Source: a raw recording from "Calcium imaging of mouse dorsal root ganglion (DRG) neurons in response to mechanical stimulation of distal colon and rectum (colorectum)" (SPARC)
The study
The authors remove mouse colorectum with its spinal nerves and T12 to S1 DRGs still attached, keep it in warm Krebs solution, stimulate the colorectum mechanically or chemically, and image ganglion neurons to find which respond and where they lie.

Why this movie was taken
It is one of many recordings made to survey colorectal sensory neurons across ganglia and stimuli; it was not chosen for its content. It shows the T12 DRG of a female mouse, 18.5 weeks, zymosan group. VGLUT2 neurons express GCaMP6f (brighter when calcium rises); only a small share of a ganglion's neurons serve the colon. The stimulus, read from the file name, is mucosal shear (fluid flow along the lining); onset is not recorded. Top: widefield fluorescence, reduced in size. Bottom: same field, aligned, each spot's rise over baseline relative to its surroundings (black none, white 5%), lightly smoothed; field-wide changes are hidden, and movement, focus shifts, debris or dust can also light up. 175 of 2100 frames kept (one in 12), listed as 0 to 34.8 s, so brief events may be missed. The record's frame rate and pixel size do not fit this file; scale unknown.

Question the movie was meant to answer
Do any neurons in this ganglion change calcium during the recording with colorectal shear, and if so, where and when?

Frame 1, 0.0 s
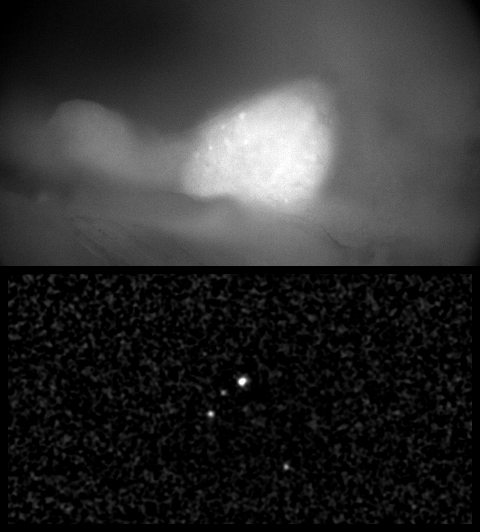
The T12 ganglion holds the cell bodies of sensory neurons whose peripheral branches run to body wall and viscera and whose central branches enter the spinal cord; only a few of them serve the colorectum. When flow shears the mucosa, sensitive endings there would depolarise, directly or through signals from the epithelium, and fire spikes that travel up the nerve. Spikes that invade the soma open voltage-gated calcium channels, and GCaMP6f reports the calcium entry, rising within tens of milliseconds and fading over a second or so as calcium is pumped out. The experiment asks which somata do this during shear; zymosan, an inflammatory agent, may have sensitised them.

The ganglion glows densely because many VGLUT2 neurons carry the indicator, with tissue that is probably nerve or root running off one side. Four somata-sized spots already stand above baseline: three along one upper flank, the strongest nearest the top, and a weaker one at the opposite, lower margin. Each coincides with a bright point in the raw image, so these are probably neurons with raised calcium. Because the rise precedes our record and shear onset is unknown, ongoing firing, an earlier stimulus or a focus difference could equally explain it. The remaining neurons show no local rise.

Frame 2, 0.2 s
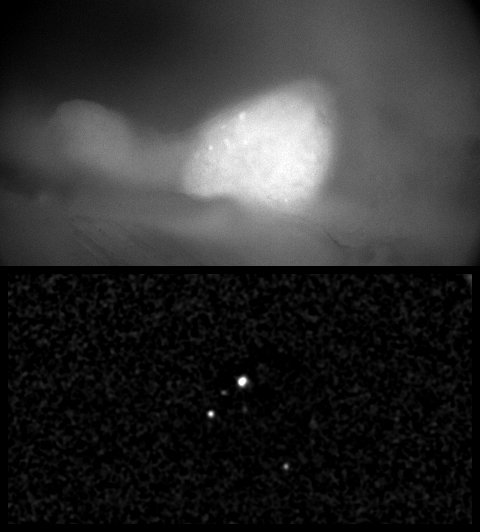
The same four neurons keep their calcium raised, and none clearly starts or stops responding over this fifth of a second. The strongest cell, near the top of the upper flank, stays at the ceiling of the display, so any further rise or small fall in it would be hidden. The flank neuron farthest from it looks slightly brighter, while the weak one between them looks dimmer. If real, these opposite drifts would suggest that each soma follows its own spike train, since calcium clears over hundreds of milliseconds once firing slows. But both changes are close to frame-to-frame noise, and one interval cannot establish them.

A very faint patch now lies deeper in the ganglion below the strongest cell, too near background to count as a response. The persistence of the four spots makes a noise flicker unlikely, though it still cannot separate sustained firing from a steady focus offset or link them to shear.

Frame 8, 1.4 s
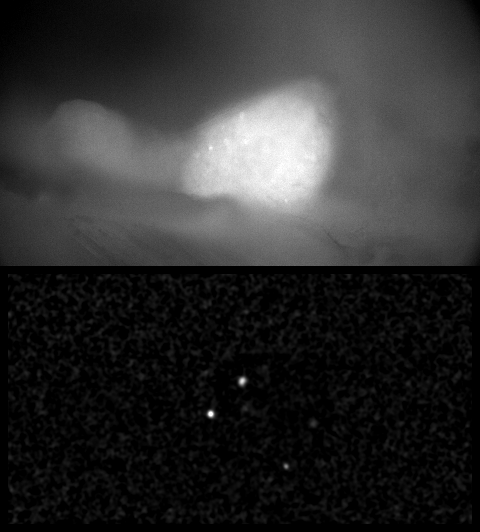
Two of the flank neurons are now losing calcium while a third keeps its own raised, so these somata are following separate time courses. The weak middle cell fades into background within about half a second, bearing out the earlier hint of dimming. The strongest cell falls more gradually and by 1.4 s has dropped below the display ceiling, its bright point in the raw ganglion dimming too. A smooth fall over about a second is what GCaMP6f would show if spiking stopped or slowed and pumps and exchangers cleared the calcium, so these two probably fired before the record began.

The far flank neuron has instead brightened slightly and holds, suggesting continued calcium entry, and the lower-margin cell stays weakly raised. Such divergence between neighbours argues against one shared focus shift, though cells at different depths could respond unequally. A faint patch toward the ganglion's opposite side remains too weak to call a response. Nothing yet ties any of this to shear.

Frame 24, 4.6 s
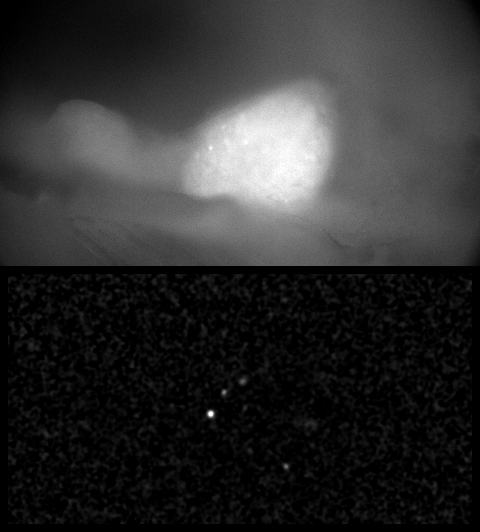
The top-of-flank neuron takes up calcium a second time, so it is firing in repeated bursts rather than winding down from one earlier discharge, as I had suggested. Its GCaMP6f signal sinks to a faint remnant by 2.0 s, starts back up at 2.4 s, reaches the display ceiling by 3.0 s and holds through 3.6 s, then falls to faint again by 4.6 s. A rise within about half a second and a fall over roughly a second fit a short spike train followed by calcium clearance.

As that neuron declines, the middle flank neuron regains calcium, emerging at 4.0 s and strengthening by 4.6 s. The staggered timing points to separate spike trains and makes a shared movement less likely. The far flank neuron and the lower-margin cell barely change; such steadiness could be tonic firing, but also a fixed brightness offset. Repeated bursts could reflect ongoing shear or spontaneous, perhaps sensitised, firing; without stimulus timing I cannot choose.

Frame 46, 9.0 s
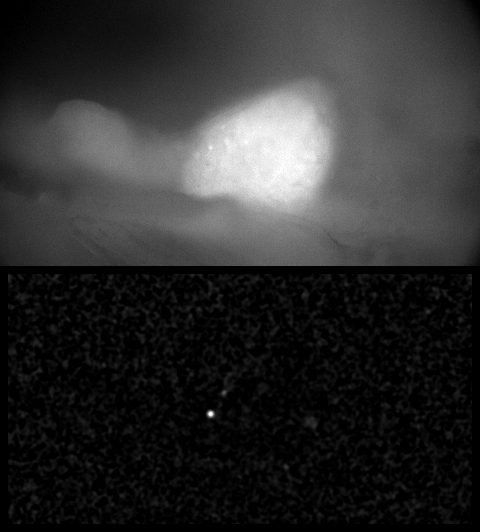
The middle flank neuron takes up calcium to its highest level so far. Its GCaMP6f signal holds at a moderate level until about 5.2 s, dips by 6.2 s, climbs to a clear peak at 7.2 s and falls back by 8.2 s, with a smaller rise near 8.6 s. A denser spike train on top of low-rate firing would produce such a peak.

The top-of-flank neuron also fires again, more weakly and briefly. Its calcium has sunk to background by 5.4 s, stands clearly raised at 6.0 s below its earlier peak, and is nearly gone by 6.8 s. A smaller transient probably means fewer spikes, although the true peak may fall between sampled times. The two cells rise about a second apart, one dipping as the other peaks, which favours separate spike trains. The top cell's rises came roughly three seconds apart, but none stands out by 9.0 s, so this is not an established rhythm.

The lower-margin neuron loses its raised calcium gradually, nearly reaching background by 8.4 s before a slight rebound; this weakens my idea of a fixed offset there. The far flank neuron stays at the display ceiling: tonic firing, persistently high calcium or a baseline offset all remain possible.

The diffuse patch toward the opposite side persists, perhaps an out-of-focus deeper cell, too weak to establish a response. Shear timing remains unknown.

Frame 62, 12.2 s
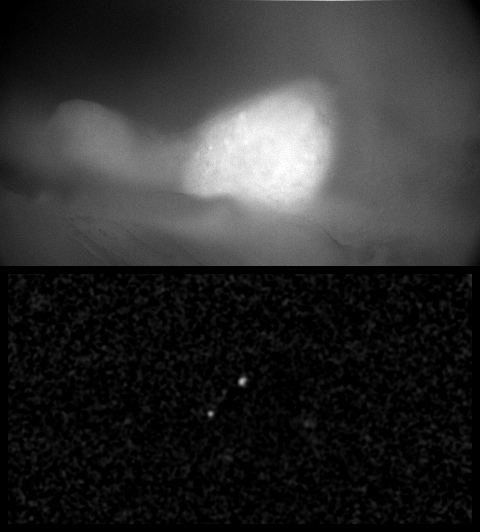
The top-of-flank neuron fires again after more than four seconds without a clear transient. Its calcium is at background through 11.6 s and strongly raised at 12.2 s, when its soma also brightens in the raw ganglion. Such an abrupt, local rise fits a new spike burst opening calcium channels. The longer gap weakens the roughly three-second spacing seen earlier and suggests irregular firing.

The far flank neuron, until now near the display ceiling, begins to lose calcium: it dims from about 10 s and is clearly lower by 12.2 s. This argues against the fixed brightness offset I had kept open. The decline is slower than the top neuron's earlier falls, so its discharge is probably tapering rather than stopping, although slow clearance of a large calcium load or slight local focus drift could contribute. The middle neuron sinks to a weak, wavering level above background. A broad, faint signal also emerges at the ganglion's lower edge from about 11 s, well away from the lower-margin neuron, perhaps a deeper cell. The opposite changes along the flank suggest independent activity, but do not show that shear drives it.

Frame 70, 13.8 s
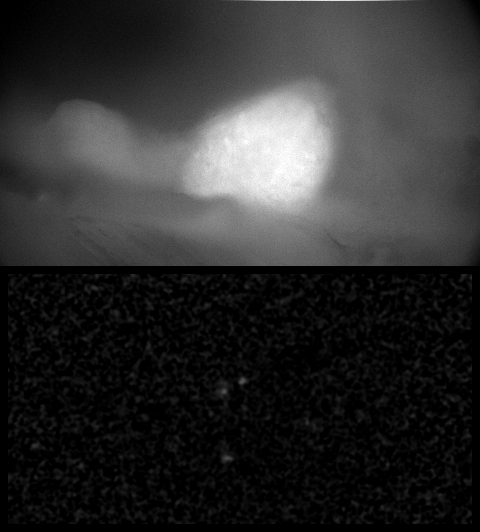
The middle flank neuron takes up calcium in another clear transient, while the far flank neuron loses almost all of its load. The middle soma strengthens from 12.4 s, peaks around 13.0 s and fades to a weak glow by 13.8 s, as a short spike burst followed by calcium clearance would produce. The far neuron sinks steadily to near background by 13.6 s, so its long discharge has probably ended.

The top neuron drops from strong to faint between 12.4 and 12.8 s, recovers to a second peak near 13.4 s and dims again. This fall takes about as long as its earlier one near 6 s, and the surrounding tissue neither shifts nor loses sharpness, so two brief bursts about 1.2 s apart are the likelier reading. The middle cell peaks in the gap between them, which supports separate spike trains.

The broad signal at the lower edge keeps strengthening over about two seconds. It lies far from the original lower-margin neuron, now at background, so it is probably a different, slightly out-of-focus cell whose calcium rises slowly. Any link to shear remains untested.

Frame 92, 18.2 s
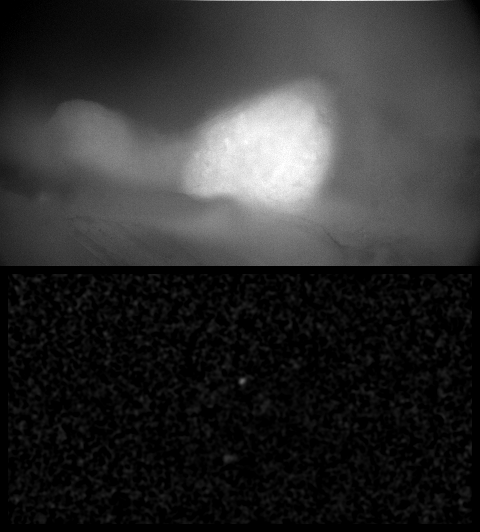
The top-of-flank neuron enters a more frequent run of calcium transients, probably from repeated spike bursts. Its GCaMP6f signal is gone by 14.6 s, then peaks at 15.8, 17.0 and 18.0 s, clearing most of the way between peaks. Intervals of about 1.0 to 1.2 s, after a pause of more than two seconds, reinforce irregular firing rather than a fixed rhythm.

The middle neuron fades by 14.8 s, rises weakly at 15.8 and again near 17.2 s, almost in step with the top cell, and is gone by 18.4 s. The pairing could mean shared sensory input, since the surrounding tissue neither shifts nor sharpens at those times, but the top cell fires alone at 18.0 s. As the middle cell fades, a broad faint glow appears beside it, toward the ganglion's edge, at 14.6 to 15.2 s. Calcium in one soma should not spread this way, so a deeper neighbour or slight local movement is likelier.

The broad signal at the lower edge stays weakly raised, and the lower-margin neuron itself stays silent. The far flank neuron shows only a slight rise at 14.4 s, then reaches background by about 15 s. Nothing here marks shear onset.

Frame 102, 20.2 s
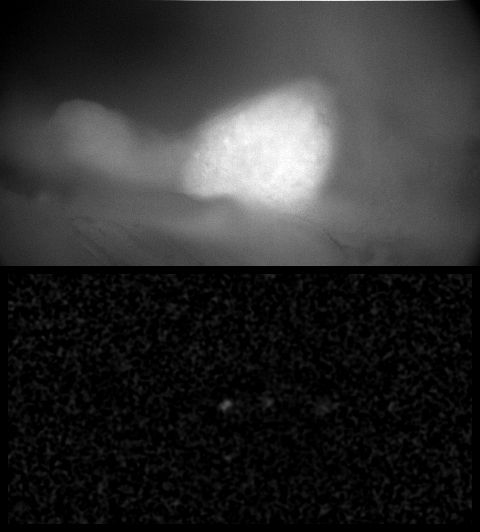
The top-of-flank neuron fires another brief burst, then goes quiet as calcium rises in a different soma. The top cell's GCaMP6f signal has fallen to near background by 18.6 s, returns strongly at 19.2 to 19.4 s and fades through 19.8 s to background by 20.2 s. This peak, about 1.4 s after the last, extends its run of closely spaced transients.

The new soma lies between the middle and far neurons, slightly deeper in the ganglion, and matches neither. Its signal, only a trace before, emerges at 19.8 s and is clearly raised by 20.2 s, as the start of a spike train would produce. It looks broader than the other active somata, so it is probably a larger cell or one below the focal plane. A permanently bright point marks its place in the raw ganglion, and the surrounding tissue neither shifts nor changes sharpness, so a focus change is unlikely to explain the rise.

Two diffuse patches deeper in and toward the opposite side also strengthen slightly; with no compact soma they remain uncertain. The lower-edge signal dims and partly recovers. The middle and far neurons are silent. Shear remains unlinked.

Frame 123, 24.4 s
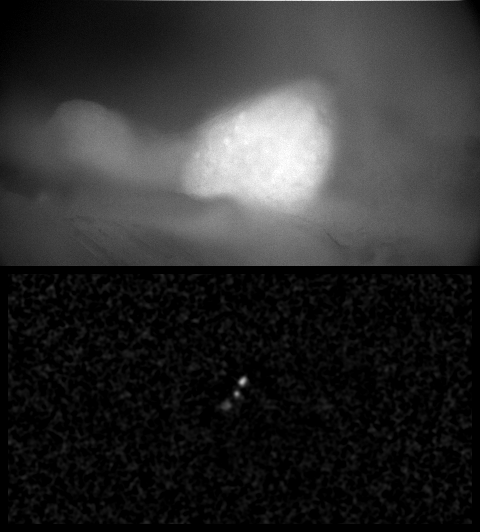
The top neuron and a newly active neighbour take up calcium together between 23.8 and 24.4 s, while the broad soma that rose near 20 s slowly loses its own. The neighbour lies just below the top cell, deeper along the flank than the middle neuron, which stays silent; I shall call it the late neuron. A slight, passing rise at its place near 21.4 s may have been an earlier weak discharge. The paired rise fits near-simultaneous bursts, perhaps from shared sensory input, though two cells can also coincide by chance.

The broad soma held a plateau from about 20.4 to 22.0 s and has since declined by about a third. Such a plateau fits continued spiking, with entry balancing clearance, and the slow fall fits a tapering discharge. The far flank neuron stays at background throughout, so this soma is not its renewed firing.

The surrounding tissue keeps its position and sharpness as the pair rises, so a shared focus shift is unlikely. A faint patch beside the flank at 23.0 to 23.8 s matches neither rising soma and disappears; it may be a deeper cell or slight movement at the ganglion's edge. The synchrony alone does not date shear onset.

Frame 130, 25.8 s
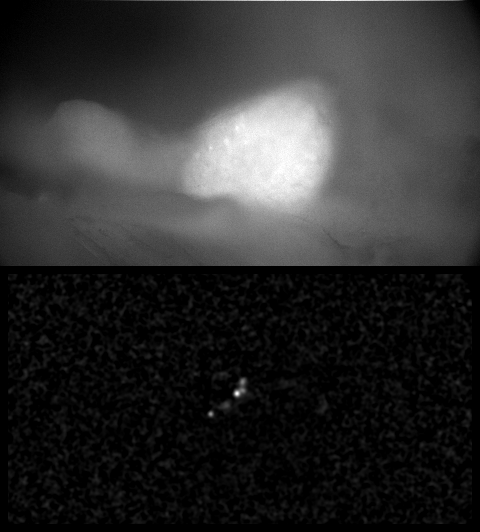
The far flank neuron begins to fire again after about ten seconds at background: its calcium shows no rise at 24.8 s, is clearly raised by 25.2 s and still climbing at 25.8 s. It occupies the same place as the soma that held its calcium high at the start, and a compact bright point returns there in the raw ganglion. A rise within 0.4 s that keeps building fits the start of a sustained spike train. The late neuron loads further, nearing the display ceiling, while the top one sags unevenly after its peak at 24.4 s, with a small second rise at 25.2 s. The paired rise near 24 s therefore does not mean their discharges stay matched.

A weaker signal also emerges from about 25.0 s between the top and late cells, possibly another soma, since it starts about a second after the late neuron. The broad soma between the middle and far neurons stays weakly raised.

Recruitment of several neurons within two seconds could reflect strengthening shear input or a shared spontaneous cause. Inactive parts of the ganglion do not sharpen or shift with it, so refocusing is unlikely to explain it, although the faint patch above the flank may be movement. Shear timing remains unresolved.

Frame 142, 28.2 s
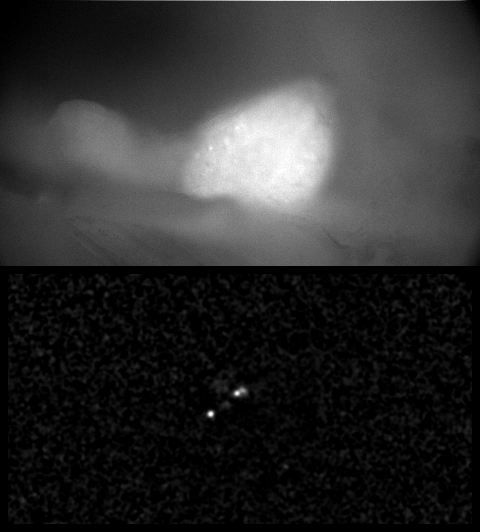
The far flank neuron keeps loading calcium in its renewed discharge. It climbs from moderate at 25.8 s to near the display ceiling by about 26.6 to 27.0 s and holds there through 28.2 s, as sustained spiking would produce with entry matching clearance. Its raw bright point strengthens too. The top neuron instead fires one more brief burst: its GCaMP6f signal jumps to the ceiling by 26.2 s, fades from 26.6 s and is gone by 27.8 s. The late neuron stays high throughout.

A shared tilt does not readily explain one cell rising and falling while its neighbours hold, so brief and sustained discharge patterns probably coexist here. The weak signal between the top and late cells outlasts the top cell's decay, which supports a separate soma, though its diffuse edge suggests a deeper cell.

The original lower-margin neuron regains a weak signal at its own place from about 27.4 s, after more than ten seconds near background, so a low-rate discharge has probably resumed there. The broad soma between the middle and far neurons weakens, and a faint patch near the middle neuron could be movement. Shear remains a possible driver, but its onset is unknown.

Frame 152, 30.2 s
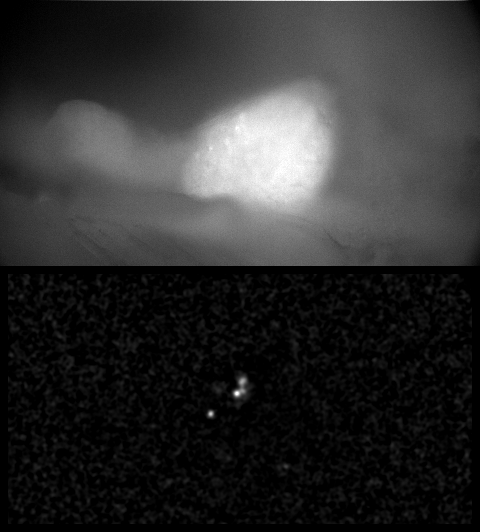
The top neuron has probably fired again after more than two seconds of quiet: at its place on the flank, calcium is at background at 29.8 s and clearly raised by 30.2 s, though below its earlier peaks. A rise within 0.4 s fits the start of another spike burst, extending this cell's irregular pattern. The late neuron stays near the display ceiling, as continued firing would produce.

The far flank neuron begins to lose calcium, slipping from its plateau after about 29 s and clearly dimmer by 30.2 s. So gradual a fall suggests its discharge is slowing rather than stopping. The soma between the top and late cells holds, then weakens slightly as a faint halo spreads around the group; the ganglion drifts a little over these two seconds, so a slight focus shift may contribute.

The lower-margin neuron's weak rise continues, peaking near 29.2 s at about half its level in the opening seconds and still present at 30.2 s, which fits low-rate firing. The broad soma between the middle and far neurons fades to background. These changes still do not tie the activity to shear.

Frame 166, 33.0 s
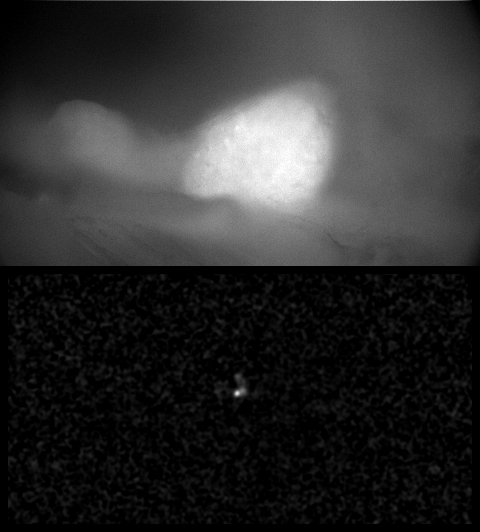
The top neuron completes the burst it was beginning, while the far flank neuron ends its discharge. The top cell's GCaMP6f signal climbs to the display ceiling by 30.6 s, stays at or near it to about 31.6 s, then fades to a faint remnant by 32.6 s, as calcium clearance after a short spike train would produce. The far neuron instead sinks over about three seconds, almost lost by 32.6 s, which suits firing that tapers off and closes an episode of roughly seven seconds.

The late neuron stays high throughout and dims only slightly by 33.0 s, so its spiking probably continues. Its weaker neighbour also persists, and the lower-margin neuron fades slowly. The top cell's rise during the far cell's fall argues against one shared drift, but the ganglion as a whole softens slightly by 33.0 s, so slight defocus may add to the late fading. The faint remnant also sits a little off the top soma, perhaps a deeper neighbour. Nothing here shows whether shear has stopped.

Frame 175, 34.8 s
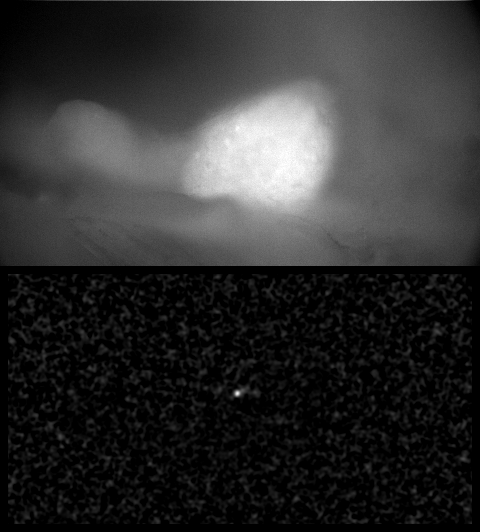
The late neuron keeps its calcium high to the end of the record while the cells around it quieten. It has now been raised for about eleven seconds, which fits sustained spiking with entry balancing clearance. The faint remnant near the top neuron fades by about 34.0 s with no new burst, and the lower-margin neuron returns to background. The late cell's weaker neighbour loses about a third of its signal after 33.8 s and remains faintly raised at the end. Its discharge may be slowing, but the ganglion stays slightly softer than at the start, so defocus could also dim a deeper cell; the last frame is grainier too, making faint signals unreliable.

The recording therefore shows several probable neurons, most of them clustered along the upper flank, changing calcium in two broad patterns: repeated brief bursts in the top cell and plateaus lasting seconds in the far, late and broad somata, with the middle and lower-margin cells showing weaker, more variable rises. These cells are candidate shear responders, but without stimulus timing, spontaneous or zymosan-sensitised firing remains equally possible.

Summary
DRG somata lie off the direct path from the gut to the cord, but spikes invade them and open calcium channels, which GCaMP6f reports. A few T12 neurons did this while most showed no local rise. The top-of-flank neuron, already raised at 0.0 s, produced eleven further brief transients, near 3, 6, 12, 13.4, 15.8, 17, 18, 19.4, 24.4, 26 and 31 s, probably from irregular spike bursts. The far flank neuron held raised calcium until about 10 s, reached background by 15 s, then fired again from 25 s to about 33 s. The middle neuron rose several times, most strongly at 7.2 and 13.0 s, and fell silent after about 18 s. A broad soma between the middle and far cells rose at 20 s and faded over about ten seconds. A late neuron below the top cell rose at 24 s and stayed high to 34.8 s, with a weaker neighbour starting about a second after it. The lower-margin neuron was weakly active early and again from about 27 to 33 s.

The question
The movie answers it partly. Calcium probably changes in at least six somata, five along the upper flank (top, middle, far, broad and late cells) and one at the lower margin. Compact raw bright points and returns to the same place support neurons. The surrounding tissue moved very little and kept its sharpness until it softened slightly in the last seconds, so shared movement explains little of this. Other recordings of this ganglion also show activity at the top, far, broad and lower-margin places. The late cell's neighbour, the broad lower-edge signal and the other diffuse patches are less certain. Without shear onset or an unstimulated period, no response can be assigned to shear; the top cell fired similar bursts in one recording probably made during distension and was silent in another shear recording. Durations also depend on an uncertain frame rate: a similar published preparation was filmed at 100 frames per second (PMC6513768), at which these 2100 frames would last 21 s.

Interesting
1. The top neuron fires in bursts while the far and late cells hold plateaus for seconds. In DRG somata, GCaMP6f separates single spikes up to about 4 Hz but not at 8 Hz (PMC6513768), so the transients may be a few spikes each and the plateaus faster trains. Mucosal afferents are generally silent at rest and burst briefly when the mucosa is stroked (PMC6288476), but nothing here assigns the top cell to that class. I am moderately confident in the contrast. Electrical recording with imaging, followed by marker staining, would test it.

2. The far neuron has two long episodes separated by roughly 10 s at background. It was also active, again in two episodes, in another shear recording, and showed no clear rise in two recordings probably made during distension. Returning mechanical input, such as flow or colon contraction, or intrinsic slow excitability could explain this. I am fairly sure of the recurrence, unsure of the cause. Logging flow and colon movement, then blocking contraction or cutting the nerve, would separate these.

3. The late cell and its weaker neighbour are active together. Colonic inflammation in mice raises gap-junction coupling between satellite glia and, in about 12% of neurons, between neurons (PMC4602093), so coupling is possible here. The neighbour's one-second lag and its fading while the late cell holds argue against scattered light alone, and also against tight electrical coupling. My confidence is low. Confocal imaging, gap-junction block and comparison with saline-treated animals would test it.

